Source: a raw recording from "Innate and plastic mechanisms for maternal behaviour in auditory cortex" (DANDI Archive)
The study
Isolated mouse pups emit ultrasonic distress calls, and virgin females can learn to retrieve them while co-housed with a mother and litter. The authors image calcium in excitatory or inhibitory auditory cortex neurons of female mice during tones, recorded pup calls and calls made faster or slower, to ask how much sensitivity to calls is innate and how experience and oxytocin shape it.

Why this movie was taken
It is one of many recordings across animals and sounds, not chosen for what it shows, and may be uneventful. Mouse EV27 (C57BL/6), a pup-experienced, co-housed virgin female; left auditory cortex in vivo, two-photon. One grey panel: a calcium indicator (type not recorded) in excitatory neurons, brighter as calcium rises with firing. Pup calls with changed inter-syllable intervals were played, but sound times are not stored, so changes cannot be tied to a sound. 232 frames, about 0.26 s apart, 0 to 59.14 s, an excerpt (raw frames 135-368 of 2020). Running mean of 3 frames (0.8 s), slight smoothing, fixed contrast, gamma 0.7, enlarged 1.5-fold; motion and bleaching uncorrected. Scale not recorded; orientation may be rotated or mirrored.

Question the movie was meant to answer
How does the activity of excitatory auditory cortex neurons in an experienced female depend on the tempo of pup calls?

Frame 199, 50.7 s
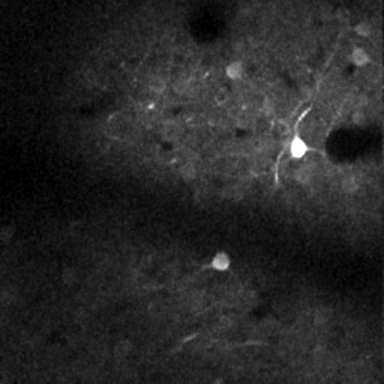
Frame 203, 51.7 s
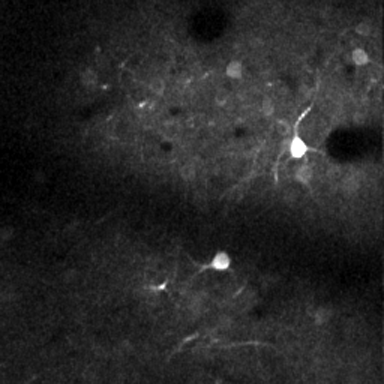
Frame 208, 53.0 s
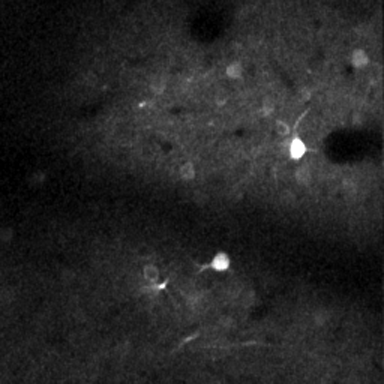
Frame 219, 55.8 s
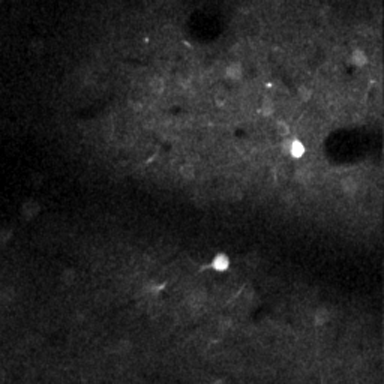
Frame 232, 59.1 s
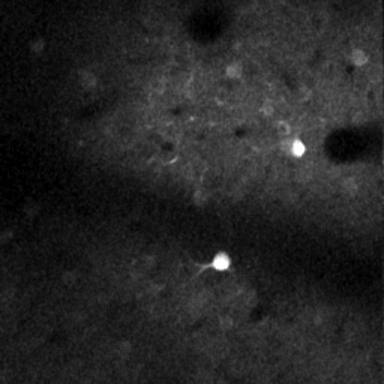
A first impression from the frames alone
Somatic calcium stays very high for about nine seconds after the dendrites go dark. Seen: the soma reaches the display limit by 49.9 s and its core is still there at 59.1 s, while the ascending, lateral and descending processes have faded to near background. The same soma began dimming soon after its bout near 46 s. Known: thin dendrites clear calcium faster than somata, but typical somatic decays are shorter than this. Inference: continued firing, a saturated indicator or a heavy calcium load. Persistent firing is the most interesting option and is unproven. Display clipping hides the real decay.

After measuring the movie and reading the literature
A bright cell body outlasts its faded dendrites
After one strong burst, a mouse auditory cortex neuron's cell body stays white on screen for about nine seconds while its dendrites fade in about two, but it is dimming behind the display limit and does much the same after three other large bursts, so persistent firing is not needed to explain it.

Two things come first. The strict test could not be run, because raw unclipped values, spikes and the indicator's name were unavailable; and the nearest substitute did not show one decay constant for all bouts. Persistent firing is unnecessary rather than disproved.

A neuron beside a dark vessel is strongly active at about 50 s. Its soma goes white and stays so to the clip's end, while its processes light and then fade. The first reader saw this correctly: at least 30 soma pixels sit at the ceiling for 9.7 s, and the apical process decays with a time constant of 1.45 s. This is 1 bout of 1 cell.

The soma is not holding steady. Its clipped area shrinks from 175 to 72 pixels, and 57 surrounding pixels that never clip decay with a constant of about 5 s. Nor are the dendrites dark: the apical process re-brightens twice, each time with the soma.

The most useful test is rec_15980517, the same cell shown with a higher ceiling. In 3 of 3 large bouts the soma outlasts the apical process, which decays in 1.1-1.9 s. Cut at the main movie's ceiling, those bouts would look white for 10.5, 14.1 and 13.3 s. The same outer pixels give 3.4-4.4 s there. A second cell in the main movie, 1 bout, shows 2.4 s in soma and 1.5 s in dendrites.

Against this reading, the bout is the slowest of the four on clipped area and on outer pixels. Smaller bouts in this movie are faster: 3.0-3.65 s and 1.6 s in the soma, 1.2 s in the outer pixels at 46 s. A dendrite-to-soma filter underpredicts the tail 2- to 3-fold. Re-activation, calcium load or saturation could each explain that; none was tested.

The soma is a dark-centred ring at onset and a filled disc in decay, and core decay is nominally slower than rim in 7 of 7 windows. A lingering nuclear signal is a reasonable inference, unproven.

Processing matters. Display clipping makes the plateau. The excerpt's end hides its length. The 3-frame mean (0.8 s) blurs onsets and slightly lengthens fast dendritic decays, so it cannot create the mismatch. Slow z drift is not excluded.

Slower decay in somata than dendrites is in print (PMC6974354; PMC6821494). The source paper could not be opened. I conclude: a real, ordinary difference in clearance, exaggerated by clipping.

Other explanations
1. Persistent somatic firing without dendritic signal (about 4%). For: slowest of 4 bouts, low-pass underprediction. Against: soma falls; rebounds coincide with dendritic ones; 517 bouts alike. Not testable without spikes.
2. Intermittent weak firing during the decay (about 60% as a contributor, part of the preferred account). For: 2 of 2 rebounds shared by soma and apical process. Inferred.
3. Nuclear signal outlasting cytoplasm (about 40% as a contributor). For: dark-centred ring at onset (517 frames 69-70, centre/rim about 1.0-1.1), filled disc in decay (about 1.8-2.1); core tau nominally longer than rim in 7 of 7 windows. Against: several differences lie within fit error; centre/rim is already 1.7-1.9 at rest; the optical section mixes compartments; PMC1950097 finds no barrier at the nuclear envelope.
4. Calcium load or indicator saturation slowing large bouts (about 30% as a contributor). For: small bouts faster in this movie. Against: the 3 large 517 bouts decay about as fast as the main movie's 31 s and 46 s bouts (3.1-4.3 against 3.0-3.65 s).
5. Z motion (about 4%). Against: stable vessel; repeat in 517.
6. Cell damage (about 3%). Against: recovery to low signal after 517 bouts A and B (C is cut by the clip's end); order of recordings not established.

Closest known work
Nearest: PMC6974354 (opened). GCaMP6s in layer 5 cells of awake mouse V1; states rise and decay are slower in soma than dendrites and cites calcium buffering. Same: soma outlasts dendrites in vivo. Differs: area, layer, known indicator, no focus on large clipped bouts. Left as new: only this cell and area, which is not a new phenomenon.
PMC6821494 (opened): motor cortex; fits a separate decay constant per dendritic segment and notes soma-dendrite decay differences.
PMC8060029 (opened): GCaMP6 with cell-attached spikes, nucleus-excluded cells, 1-5 spike events; not large bouts.
PMC9699699 (opened): nuclear filling of GCaMP after long expression; here the filled core varies with activity.
PMC1950097 (opened): calcium crosses the nuclear envelope freely.
PMC9795003 (opened): cultured neurons, faster-developing dendritic and larger, slower somatic signals.
PMC2262942 (opened): nothing decisive.
PMC3777791 (tried, unavailable).
PMC4689513 (opening only): persistent firing after short stimuli; not tested here.

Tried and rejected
Template amplitudes past the clip in the main movie: unstable and biased on validation; replaced by clipped area and never-clipped outer pixels. Outer pixels can include neighbour, neuropil and dendrite-base signal. Low-pass model from dendrite to soma: poor transfer to the main movie. Apical fits in three late 517 windows failed (R2 0.06-0.11; signal near noise) and are not used. Focus loss: no support. Rec_15980526 is another field, no repeat of this cell. The first ROI cut off the upper soma; superseded by a check.

